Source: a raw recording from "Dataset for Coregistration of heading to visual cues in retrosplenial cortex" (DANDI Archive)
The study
The authors ask how retrosplenial cortex aligns the sense of heading with visual landmarks. Awake head-fixed mice stand in an air-floated circular chamber with cues on its wall. A motor turns the chamber and the mouse walks along with the floor, so its heading relative to the cues changed while its head stays still. Local neurons, or in other sessions incoming axons, are imaged by two-photon microscopy.

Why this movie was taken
It is one recording of many, from a session with identical cues on opposite walls, and was not chosen for what it shows. Male mouse SKKS100 (Slc17a7-Cre, TITL-GCaMP6s): excitatory cell bodies and neuropil express GCaMP6s (grey, brighter when a neuron fires). One fluorescence panel, 1.82 µm per pixel. The excerpt is 180 frames over 53.7 s, about 0.3 s apart, each averaging 3 raw frames, with 2x2 binning, light smoothing and fixed contrast; brief events are blurred, and motion and bleaching are uncorrected. Chamber still 0 to 3.8 s at heading 135°, then turning at about 20°/s to the end; back at the starting heading at 21.5 and 39.2 s. Lighting is not recorded.

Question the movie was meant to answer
Does the activity of individual neurons vary with chamber rotation or heading and, if so, at which headings, and is it the same on each turn?

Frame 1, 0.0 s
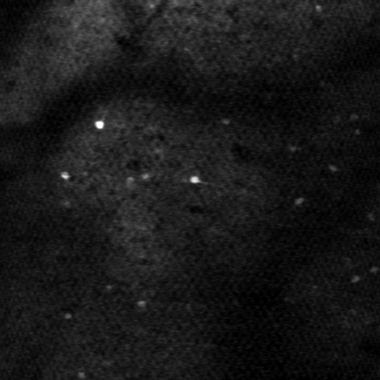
Excitatory neurons of retrosplenial cortex are being filmed here in an awake mouse while the chamber is still at heading 135°. This region combines visual input with head-direction signals relayed largely through the anterior thalamus, and its pyramidal cells excite one another and local interneurons, which this Cre line leaves unlabelled. When a labelled cell spikes, calcium enters through voltage-gated channels, binds GCaMP6s and raises its fluorescence, which then decays over a second or more, so brightness lags and smooths firing. Once the chamber turns, the cues sweep past while the head stays still, leaving vision and walking, rather than vestibular input, to update heading. Identical cues on opposite walls make headings 180° apart look alike, so a landmark-driven cell could respond twice per turn and a true heading cell once.

At present activity looks sparse: a few somata are very bright, two of them with a thin process, probably a dendrite, filled with indicator, while a scattering of others are dim against diffuse neuropil. Most labelled cells are probably near baseline and hidden in that haze. The broad dark bands are probably shadows of surface vessels. One frame cannot separate recent firing from high resting calcium or strong expression, so the brightest cells may simply be constantly bright.

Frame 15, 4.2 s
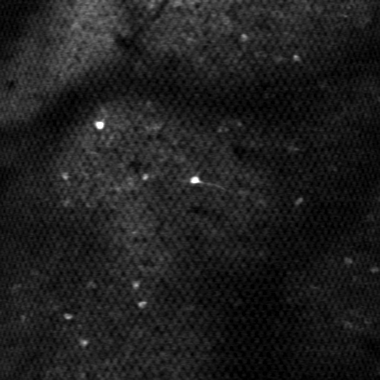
Before the chamber has meaningfully turned, activity is already changing, so some firing here does not depend on rotation. While the chamber is still, the diffuse neuropil and dim somata brighten gradually, so the whole field gains about a fifth by 3.9 s. This probably reflects slowly rising shared input, as when a mouse becomes aroused or starts to move, though neither is recorded here. The central cell brightens within about 0.6 s and its process becomes traceable much farther. Calcium probably rose in both compartments during a burst, although a small focal shift could also expose the process.

Two neurons beyond the large vessel brighten by about 2.1 s, one in the lower field climbs steadily from 0.6 s and another switches on at 2.7 s. The leftmost bright soma loses about half its signal by 3.6 s, as expected when spiking falls and calcium is cleared. The very bright soma near the vessel stays at the display limit, so it may be constantly bright or hiding changes.

Rotation began only about 0.3 s ago, some 6° of turn, too little for slow GCaMP6s to show a clear response. Heading tuning cannot yet be judged.

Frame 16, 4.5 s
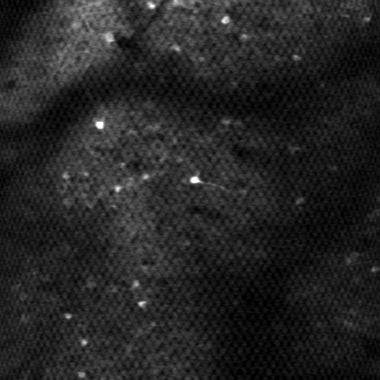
About 0.6 s into the turn, roughly 12° from the starting heading, excitatory neurons across the whole field brighten together within a single 0.3 s step. Field brightness jumps by about a fifth; about fifteen somata rise clearly, at least four of them beyond the large vessel and a bright one beside the central group, and none falls comparably. The neuropil rises everywhere at the same time. GCaMP6s can rise this fast after a burst, so rotation onset probably recruited them through moving cues, walking or arousal. Many cells responding at once suggests a shared onset signal more than heading tuning. The field also brightens within about a second of rotation onset in four other recordings from this study, two of them from this mouse, so the response is reproducible.

A small axial shift of the brain as the mouse starts to move could add to it: fine fibres emerge in the neuropil beyond the vessel, the central neuron shows a second short process and a ring-shaped soma appears. Such shifts accompany running in head-fixed mice and make some structures brighter and others dimmer (PMC7318612). The one-sided rise here therefore favours firing as the larger contribution.

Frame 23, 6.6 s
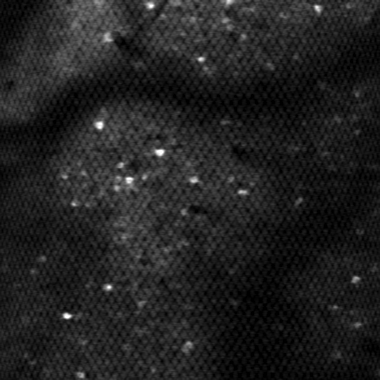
Different excitatory neurons become prominent as the shared onset response passes its peak and the turn carries the mouse from about 12° to 55° past its starting heading. Field brightness peaks at about 4.8 s, some 60% above its starting level, and the cells beyond the vessel that led the rise then lose half their signal in about 1.5 s, in keeping with firing that stops and GCaMP6s that slowly releases calcium. A neuron upstream of the central cell, toward the large vessel, emerges by 5.1 s, is very bright by 6.0 s and stays so. The main neuron of the cluster below it follows at 6.3 s, and others appear beside the central cell and in the lower field by about 6.0 s. The central cell loses its process by about 5.4 s and fades.

Staggered onsets and slow fading suit heading- or cue-related firing layered on the onset response. However, the fine fibres beyond the vessel also dissolve and some dark vessel-like gaps change shape, so the focal plane may have drifted too, and slow drift would also make cells fade gradually. Tuned cells should recur near 24.3 s; landmark-driven ones perhaps also near 15.4 s.

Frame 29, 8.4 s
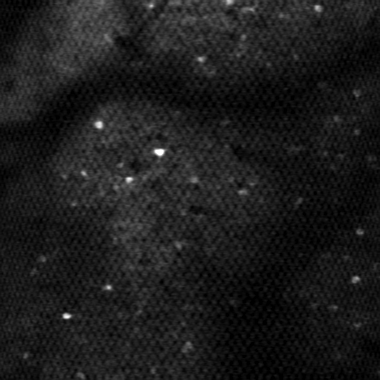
Most of the neurons active earlier in the turn are quietening as the chamber goes from about 56° to 93° past the starting heading, while a few others hold up or take over. Several cells beyond the vessel, most of the central cluster and the two bright cells beside it fade over about 1 to 2 s, in keeping with GCaMP6s decay after firing falls. The neuron that emerged at 5.1 s between the cluster and the vessel does the opposite: it brightens further by about 7.2 s and then stays at the display limit, so it probably keeps firing. The main cluster neuron also stays bright. Thin processes on the former are clear only around 7.2 s, too briefly to separate dendritic calcium from a small focal shift.

A dim cell at the outer edge of the cluster and one across the field, beyond the dark band, brighten by 8.1 to 8.4 s. Opposite changes in neighbours argue against uniform bleaching, but slow focal drift could still contribute. If tuned to heading, these late cells should return near 26 s; responses to the repeated cue should also appear near 17 s.

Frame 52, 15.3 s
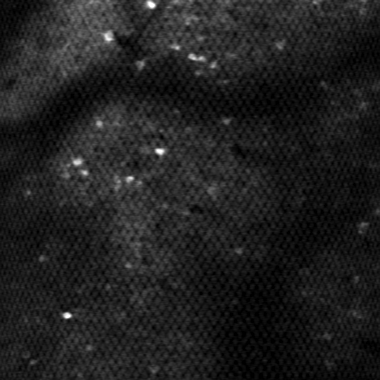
The excitatory population stays sparse through most of this half-turn, carried by a few long-active cells, and then a shared rise comes as the mouse reaches about 230° past its starting heading. The neuron on the near side of the vessel peaks around 9.6 s and then fades over several seconds, longer than GCaMP6s decay alone, so its firing probably tapers off. The main cluster neuron and the long-bright neuron that emerged at 5.1 s stay bright from about 50° onward, too broad a range for a narrow heading field. One vessel-edge neuron switches on near 12 s, and one soma in the lower field dims by 10.8 s but is bright again at 15.3 s.

Between 14.1 and 15.3 s, several somata beyond the vessel and one at the cluster's outer edge brighten together, along with a neuropil gain of about a fifth. At least three of the cells beyond the vessel also rose at rotation onset, so this is partly the same set recruited again. The tissue shifts by about 3 µm near 14.7 s, and the main cluster and long-bright neurons dip just afterwards, so movement contributes.

This heading is nearly opposite that at 6.4 s, so cue repetition is possible, but a match requires the same cells. Heading-tuned cells should return near 33 s; cue-driven ones also near 24 s.

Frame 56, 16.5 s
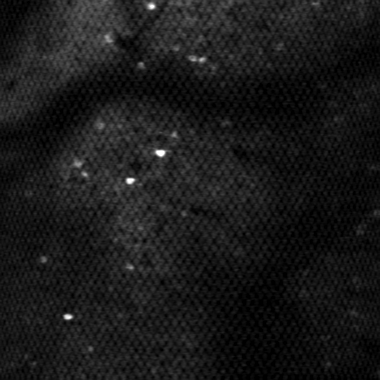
The shared rise near 230° is ending as the chamber reaches about 258° past its starting heading, and what remains is a small set of neurons that were active before it. Most somata beyond the vessel and the pair at the cluster's outer edge fade steadily over 1.2 s, with the neuropil dimming too, as expected if firing fell and GCaMP6s is releasing its calcium.

The main cluster neuron and the long-bright neuron between it and the vessel recover together by about 15.9 s from their brief dip, returning to the levels they held before it. This is continued firing more than fresh recruitment at this heading, and a dip shared by two saturated neighbours just after a tissue shift was probably partly focal. The main cluster neuron has now been bright over some 200° of the turn, so a narrow heading field does not explain it.

A faint cell beside the long-bright neuron emerges by 16.2 s and a fine process appears there at 16.5 s. Selective drive is possible, but the tissue shifts slightly as a whole and a small dark gap changes shape, so some focal change is likely.

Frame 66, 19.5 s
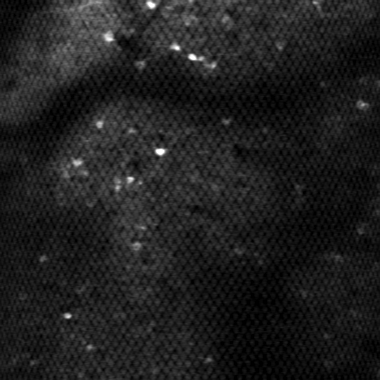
After a lull, a second wave of excitatory activity builds as the chamber goes from about 275° to 319° past its starting heading. Between 17.4 and 18.0 s, two neurons along the far edge of the vessel brighten abruptly, and a soma beside the main cluster neuron emerges. Others join by 18.6 to 19.5 s at the cluster's outer edge, below it and far across the field. One of the vessel-edge neurons had been fading at 16.5 s, so its return within a few seconds fits poorly with one narrow heading field.

The main cluster neuron weakens from about 17.4 s, the cell beside the long-bright neuron fades, and a bright lower-field soma dims, so recruitment is not uniform. By 19.5 s, however, fine fibres and brighter neuropil reappear beyond the vessel while the tissue shifts slightly, so focus probably adds to the late wave.

If heading drives the 18.0 s responders, they should return near 35.7 s; cue-driven cells also near 26.9 s.

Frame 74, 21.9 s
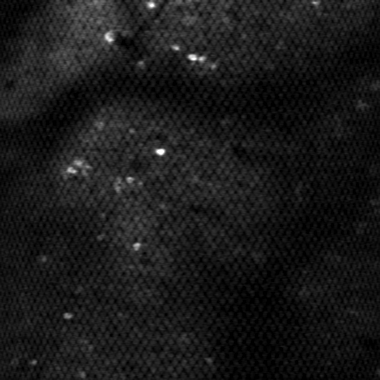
Shared activity rises once more before subsiding, as the chamber completes its first full turn. The late wave dips by 20.1 s, then the field brightens again by about 10% at 20.4 to 20.7 s, near 340°, with outer-edge and cluster cells contributing. On top of this, one excitatory neuron at the lower outer edge goes from undetectable to very bright between 20.4 and 21.0 s and peaks at 21.3 s, after the shared signal has begun to fall. The neighbour above it changes much less, so a selective burst probably adds to the shared input. A soma in the middle of the lower field also brightens by 20.7 to 21.0 s and stays up.

Elsewhere, vessel-edge neurons, the cell across the field and the bright lower soma fade over 1 to 2 s, as do the neuropil and the fine fibres beyond the vessel. Falling activity with calcium clearance fits, but defocus probably contributes.

Heading tuning predicts the outer-edge cell's return near 38.7 s; cue tuning adds about 29.8 s. The chamber is now passing its starting heading without stopping, so a repeat of the 4.5 s brightening near 22.2 s would favour heading over rotation onset.

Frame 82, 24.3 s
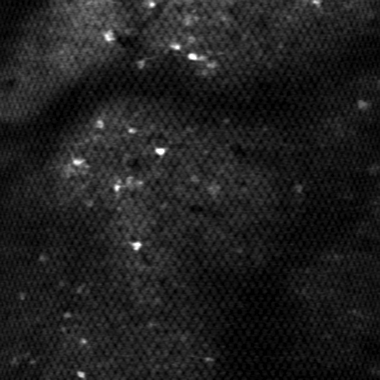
The retrosplenial population quietens early in the second turn, then many excitatory neurons brighten together at about 50° past the starting heading. No general brightening repeats at 22.2 s, so the 4.5 s event more likely reflected rotation onset, behaviour or movement than heading. Most dim somata keep fading until 23.4 s.

By 24.0 s, cells between the vessel and the cluster, a neighbour of the main cluster neuron, the soma below the cluster and several lower-field cells are much brighter, with a neuropil gain of about a fifth. At the outer edge, the upper neuron brightens while its lower neighbour, which burst at 21.0 s, fades; such divergence suggests selective firing.

The timing alone fits both the return of the 6.0 to 6.6 s activity and a cue-driven repeat of 15.3 s, but the cells do not. The active set resembles that of the waves at 19 to 21 s (pattern correlation about 0.6), and resembles neither the set at 15.3 s (about 0) nor that at 6.3 s (about -0.4). The main cluster neuron stays dim and the lower-field cell that burst at 6.3 s is silent. A shared input such as arousal or walking, reaching whichever cells are currently excitable, fits better, and a fine process newly visible beside the vessel suggests a focal shift too.

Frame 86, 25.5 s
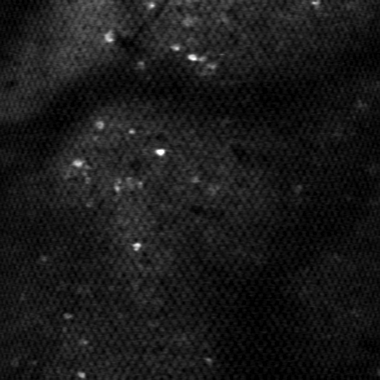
The shared burst is subsiding as the chamber turns from about 57° to 81° past its starting heading, with no comparably broad group replacing it. The neighbour of the main cluster neuron, the soma below the cluster, several lower-field cells and the cell across the field dim progressively over 1.2 s, as expected if firing fell and GCaMP6s is releasing calcium. The long-bright neuron stays at the display limit, and the cells beyond the vessel fade unevenly.

The upper outer-edge neuron shows a short process at 24.6 to 24.9 s, then both soma and process weaken. The process beside the vessel disappears early, and the soma nearest the vessel becomes ring-shaped, its nucleus probably showing as indicator-free, so a small focal shift probably contributes.

The main cluster neuron, bright at these headings on the first turn from 6.3 s, is near its baseline now, so its earlier activity does not recur with heading. The long-bright neuron is high on both turns, but it has been high at every heading since 6 s, so that is no sign of tuning.

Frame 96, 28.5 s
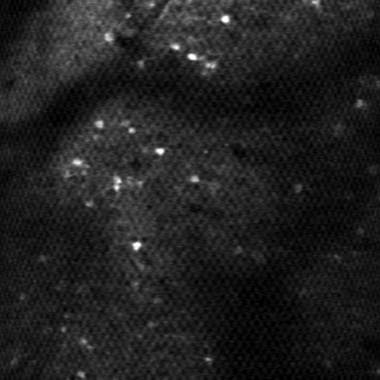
The population keeps quietening from about 80° to 125° past the starting heading, except for one excitatory neuron, and then a broad wave of activity follows. The exception is the central cell of the first seconds, silent since about 10 s: it brightens again by 26.1 s, with its thin process, probably a dendrite, clearest at 26.1 to 26.4 s. It stays up for about 2 s and dims by 28.5 s, while its neighbours were low, so a selective burst is likely. Heading tuning predicts its return near 43.8 s, and cue tuning near 35 s as well.

A neuron far beyond the vessel climbs from 27.6 to 28.5 s. Between 27.9 and 28.5 s, cells flanking the main cluster neuron, the soma below the cluster, vessel-edge cells and cells across the field brighten together, with a neuropil gain of about a quarter. The first turn was sparse at this heading (10.8 s), which speaks against heading. A wave did come half a turn ago, at 19.5 s, but others came at 15.0, 20.7 and 24.3 s, and today's active set is closer to that at 24.3 s (pattern correlation about 0.6) than to that at 19.5 s (about 0.4). Resemblance to the most recent wave suits a shared recurring input better than cue locking. Fine fibres beyond the vessel reappear, so a focal shift remains plausible.

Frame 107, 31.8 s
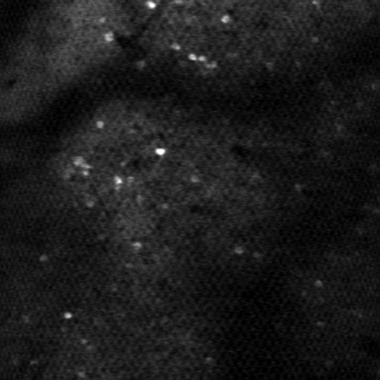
Instead of simply subsiding, shared activity dips and rises again to a stronger peak as the chamber goes from about 142° to 210° past its starting heading. The field dims by 29.4 s, peaks again at about 30.6 s near 185°, its highest level since rotation onset, then falls quickly by 31.8 s. The soma below the cluster, a neuron near the vessel and the outermost vessel-edge cell dim over 2 to 3 s through this, suggesting firing that tapers off before GCaMP6s clears its calcium. The long-bright neuron remains at the display limit.

The second rise brings in partly different cells: a neuron beyond the vessel doubles by 30.0 s, one between the vessel-edge neurons by 30.3 s, the left-hand neighbour of the main cluster neuron peaks at 30.0 s and a soma in the outer lower field brightens at 30.6 s. At the outer edge, a cell just inside the upper neuron brightens at 30.3 to 30.6 s. The lower outer-edge cell that burst at 21.0 s lies farther out and reaches only about a quarter of that brightness, so the return predicted by cue tuning does not occur.

Fibres beyond the vessel vanish as a dark gap there sharpens around 30 s, so a focal shift probably contributes. The 24.3 s burst, if cue-driven, should recur near 33 s.

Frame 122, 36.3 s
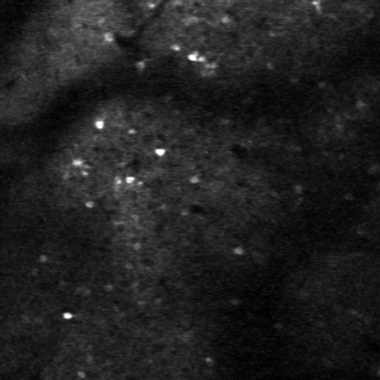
The retrosplenial population quietens until about 34.2 s, then shared activity builds in two steps, at about 35.4 and 36.3 s, as the chamber nears 300° past its starting heading. No burst appears near 33 s, so neither heading nor cue reliably explains those at 15.3 and 24.3 s.

The process-bearing central cell brightens first, at 34.5 to 34.8 s, then fades by 36.3 s. This is the half-turn return that cue tuning predicted from its 26.1 s burst, but half a turn before that, near 17.4 s, it barely rose, so one match is weak evidence.

Vessel-edge and outer-edge cells rise by 35.4 s. At 36.3 s the main cluster neuron jumps from baseline to the display limit within a single 0.3 s step, together with the neuron near the vessel that was bright at 0 s. Such a fast joint rise fits bursts driven by a common input. The main cluster neuron had been dim since about 23 s, including at most headings where it was bright on the first turn.

Shared rises have come at 24.3, 28.8, 30.6 and now 35.4 to 36.3 s, unevenly spaced, so pairs about half a turn apart are expected by chance. Fine fibres beyond the vessel reappear, so recurring movement or focal shift could add to the pattern.

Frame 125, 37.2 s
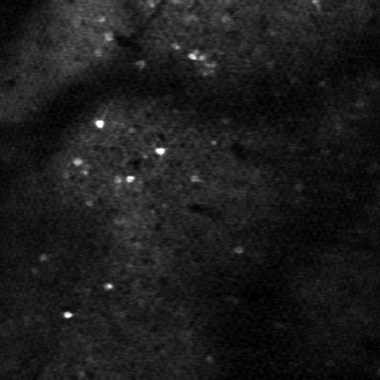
The rise at 36.3 s is already subsiding as the chamber goes from about 301° to 319° past its starting heading, but several excitatory neurons diverge from it. Vessel-edge and outer-edge cells, and the neighbours of the main cluster neuron, dim gradually over 0.9 s as GCaMP6s releases calcium. The neuron near the vessel instead stays at the display limit with a thin process, probably a dendrite, so it probably keeps firing, and the main cluster neuron also stays bright. In the lower field, a faint soma brightens sharply by 36.6 s and stays up while its brighter neighbour barely changes, as a selective burst would do.

This lower-field soma last burst at about 6.3 s, near 49° past the start, and was silent between. Its two bursts lie neither at one heading nor half a turn apart.

The decline also weakens precise half-turn repetition of the population: the 27.9 to 28.5 s rise should recur near 36.8 to 37.4 s, when most cells are now fading. Two dim somata beyond the vessel and a small one beside the central group emerge while dark gaps change shape, so focus probably shifts too. If the cue drives the lower-field soma, it should return near 45.4 s; a heading-only return would fall just after the excerpt ends.

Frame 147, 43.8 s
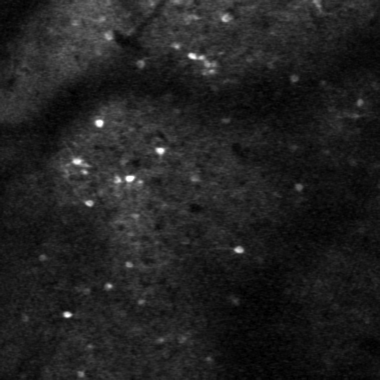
The retrosplenial population is fairly quiet as the chamber passes its starting heading, apart from a modest shared rise near 38.7 s, and then many excitatory neurons activate together between 42.6 and 43.8 s, at about 69 to 93° past it. The main cluster neuron and outer-edge cells dim until about 40.5 s, and the lower-field soma loses half its signal by 39.3 s, so its burst was brief. Two somata below the cluster climb earlier than the rest, by 41.1 to 41.7 s, suggesting separate drive. The upper outer-edge neuron, the main cluster neuron with its neighbours, the cell across the field and several lower-field cells then brighten with the neuropil.

The active set closely resembles that at 36.3 s (pattern correlation about 0.7), 7.5 s and about 154° earlier. That is some 26° short of a half-turn, so loose cue locking is possible for this pair. However, no matching burst comes at 41.7 s, one turn after that at 24.0 s, the lower outer-edge cell does not return near 38.7 s as heading tuning predicted, and shared rises also came at 28.8, 30.6 and 38.7 s, at unrelated headings. Recurring walking or arousal therefore seems likelier. Reappearing fine fibres and a ring-shaped soma beside the long-bright neuron suggest that focus contributes too.

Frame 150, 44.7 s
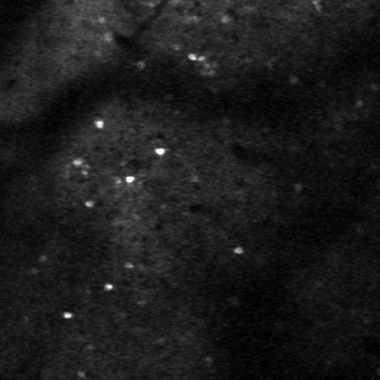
The broad wave at 43.8 s is already subsiding at about 94 to 112° past the starting heading, while one lower-field excitatory neuron rises against it. The upper outer-edge neuron, the flanking neighbours of the main cluster neuron, vessel-edge somata and the cell across the field dim progressively over 0.9 s along with the neuropil, as expected if firing stopped and GCaMP6s is releasing calcium. The main cluster and long-bright neurons stay near the display limit, so modest changes in them would be hidden.

The lower-field neuron brightens by 44.1 s and stays up while its brighter neighbour holds steady, suggesting a selective burst. It is the cell that burst at 6.3 and 36.6 s. The last two bursts are about 26° short of a half-turn apart, but the three together, near 49°, 307° and 102°, fit no single heading or opposite pair. Its last two bursts each began with a shared wave, so a common input gating a few responsive cells is likelier.

A fibre across the field and a thin process on a lower soma also vanish, and a ring-shaped soma shows clearly only at 44.1 s, so a small focal shift probably contributes to the fading.

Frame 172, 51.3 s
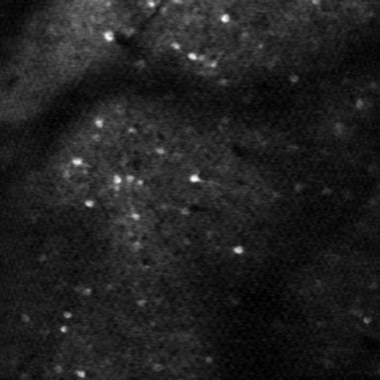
Two shared waves arrive in this interval, peaking at about 48.3 s and starting again by 51.3 s, near 186° and 246° past the starting heading, while two long-active excitatory neurons quieten. In the first, several somata beyond the vessel jump within about 0.6 s at 48.0 to 48.3 s and the neuropil gains about a quarter. In the second, the upper outer-edge neuron, the main cluster neuron's neighbours and several vessel-edge cells brighten with the neuropil.

The first wave comes one full turn after that at 30.6 s, and one cell beyond the vessel jumped both times. However, it was quiet one turn earlier still, and the two active sets are otherwise unrelated (pattern correlation about 0). The heading at 51.3 s was quiet one turn ago near 33.6 s. Rises only 3 s apart at different headings favour recurring walking or arousal, with focus probably contributing.

The main cluster neuron dims by 46.8 s, flickers with the first wave and falls again; the long-bright neuron declines from about 48.0 s, as GCaMP6s releases calcium after firing falls, so neither is simply bright at rest. The process-bearing central cell climbs from 45.3 s to a peak near 50.7 s, with its long thin process, probably a dendrite, showing. A half-turn repeat of its 34.8 s burst was due near 43.7 s, when it was at a low, so its cue locking looks doubtful.

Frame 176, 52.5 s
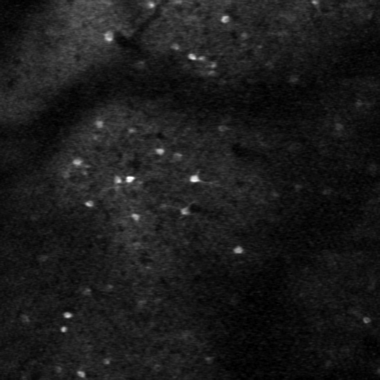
The wave at 51.3 s is already fading at about 246 to 270° past the starting heading, as the main cluster neuron joins it late and holds on. It jumps from dim to the display limit between 51.3 and 51.9 s and stays there, while its flanking neighbours dim; a focal shift alone would not readily produce such a fast, opposite change. The long-bright neuron, recently quiet, and a faint companion also brighten by 51.6 s, whereas vessel-edge and upper outer-edge cells dim gradually, as GCaMP6s clearing calcium would.

The main cluster neuron made the same sudden jump at 36.3 and 43.5 s, near 301° and 89°, each time during a shared rise. On the first turn it was bright over most headings, and it was dim through most of the second. Its activity therefore follows the shared waves more than heading, and something slower, perhaps behavioural state, seems to decide whether it responds.

A central-group soma brightens from 51.6 s and shows several short processes, probably dendrites, by 52.5 s. Sharper dark gaps and a ring-shaped soma beyond the vessel suggest a focal shift contributes.

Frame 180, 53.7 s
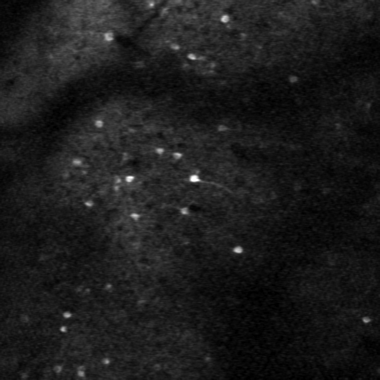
The last wave keeps fading as the chamber reaches about 294° past its starting heading, while a few excitatory neurons hold up or rise. The upper outer-edge neuron, the left-hand neighbour of the main cluster neuron and a vessel-edge cell dim over 1.2 s as GCaMP6s releases calcium, but the main cluster neuron stays near the display limit, so it probably keeps firing. The companion of the long-bright neuron doubles steadily as that neuron softens slightly. The process-bearing central cell, which sagged slightly at about 52 s, is at the display limit again, and its process, probably a dendrite, becomes traceable much farther by 53.1 s. Meanwhile a soma below it loses its short processes, so calcium and a small focal shift probably both contribute.

Over nearly three turns, individual neurons clearly vary, but no cell followed here repeats reliably at one heading or at opposite headings. Shared waves dominate, recurring at irregular intervals of about 1 to 6 s once past 15 s and at unrelated headings. They are probably linked to walking or arousal, neither of which is recorded here. Weak tuning remains possible and would need motion-corrected traces over more turns.

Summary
Retrosplenial excitatory neurons combine visual, self-motion and head-direction inputs. When they spike, calcium enters and GCaMP6s brightens, lagging and smoothing the firing. Activity here was sparse, but the whole field brightened by about a fifth while the chamber was still. It jumped further at 4.5 s, just after rotation began, and peaked at 4.8 s, the largest shared response of the excerpt. Four other recordings from the study brighten at rotation onset too. No such jump followed when the chamber next passed that heading (about 22.2 s).

Later shared rises peaked near 15.0, 19.5, 20.7, 24.3, 28.8, 30.6, 36.3, 38.7, 43.8, 48.3 and 51.3 s, irregularly, about 1 to 6 s apart. Most lifted nearly the whole neuropil by 10 to 27%, with far more somata rising than falling; those at 20.7, 30.6 and 38.7 s were more mixed. Successive waves usually recruited overlapping cells, and the set changed gradually. Fine fibres, ring-shaped somata and shifts of up to about 3 µm show that movement contributed throughout.

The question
Partly. Individual neurons clearly vary during the turns, and many respond around rotation onset, but I found no reliable heading preference. Among about 60 active somata, with slow trends removed, only about 5% correlated well with themselves one turn later and 2% half a turn later, no more than at arbitrary delays.

Single cells agree. The main cluster neuron is bright from about 50° to 330° on the first turn, dim through most of the second, then jumps at 36.3, 43.5 and 51.6 s (about 301°, 89° and 252°), each during a shared rise. A lower-field cell bursts near 49°, 307° and 102°. The process-bearing central cell is bright at 0 to 5 s and near 26, 35 and 50 s, with one half-turn match that fails to repeat.

Under three turns, one brief rest, slow indicator decay and uncorrected motion cannot exclude tuning in a minority. In freely moving mice only about 12% of recorded retrosplenial units were head-direction cells (PMC10932540).

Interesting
1. Shared waves recur irregularly and are not locked to heading or to the 8.9 s half-turn. They could follow walking bouts or arousal, since retrosplenial place cells in treadmill mice fire in sequence during movement but not stillness (PMC5557927), or partly repeated focal movement. Confidence: moderate to high for the irregular timing, low for the cause. Test: record walking and pupil size alongside a calcium-independent second fluorophore, with the chamber both turning and still.

2. One neuron stays bright for about 42 s, across two turns, then dims from 48 s and is only moderate at 53.7 s. It may fire persistently, carrying a slow state rather than heading, though display saturation hides its fluctuations. Confidence: low to moderate. Test: unsaturated traces, volumetric imaging, or targeted electrical recording.

3. Near neighbours diverge: a lower outer-edge cell goes from undetectable to very bright in 0.6 s at 21.0 s while the one above barely changes, and the main cluster neuron jumps at 51.3 to 51.9 s as its flanking cells dim. Distinct inputs or local inhibition could separate them. Confidence: moderate for divergence, low for inhibition. Test: neuropil-corrected correlations over many turns, then interneuron silencing.

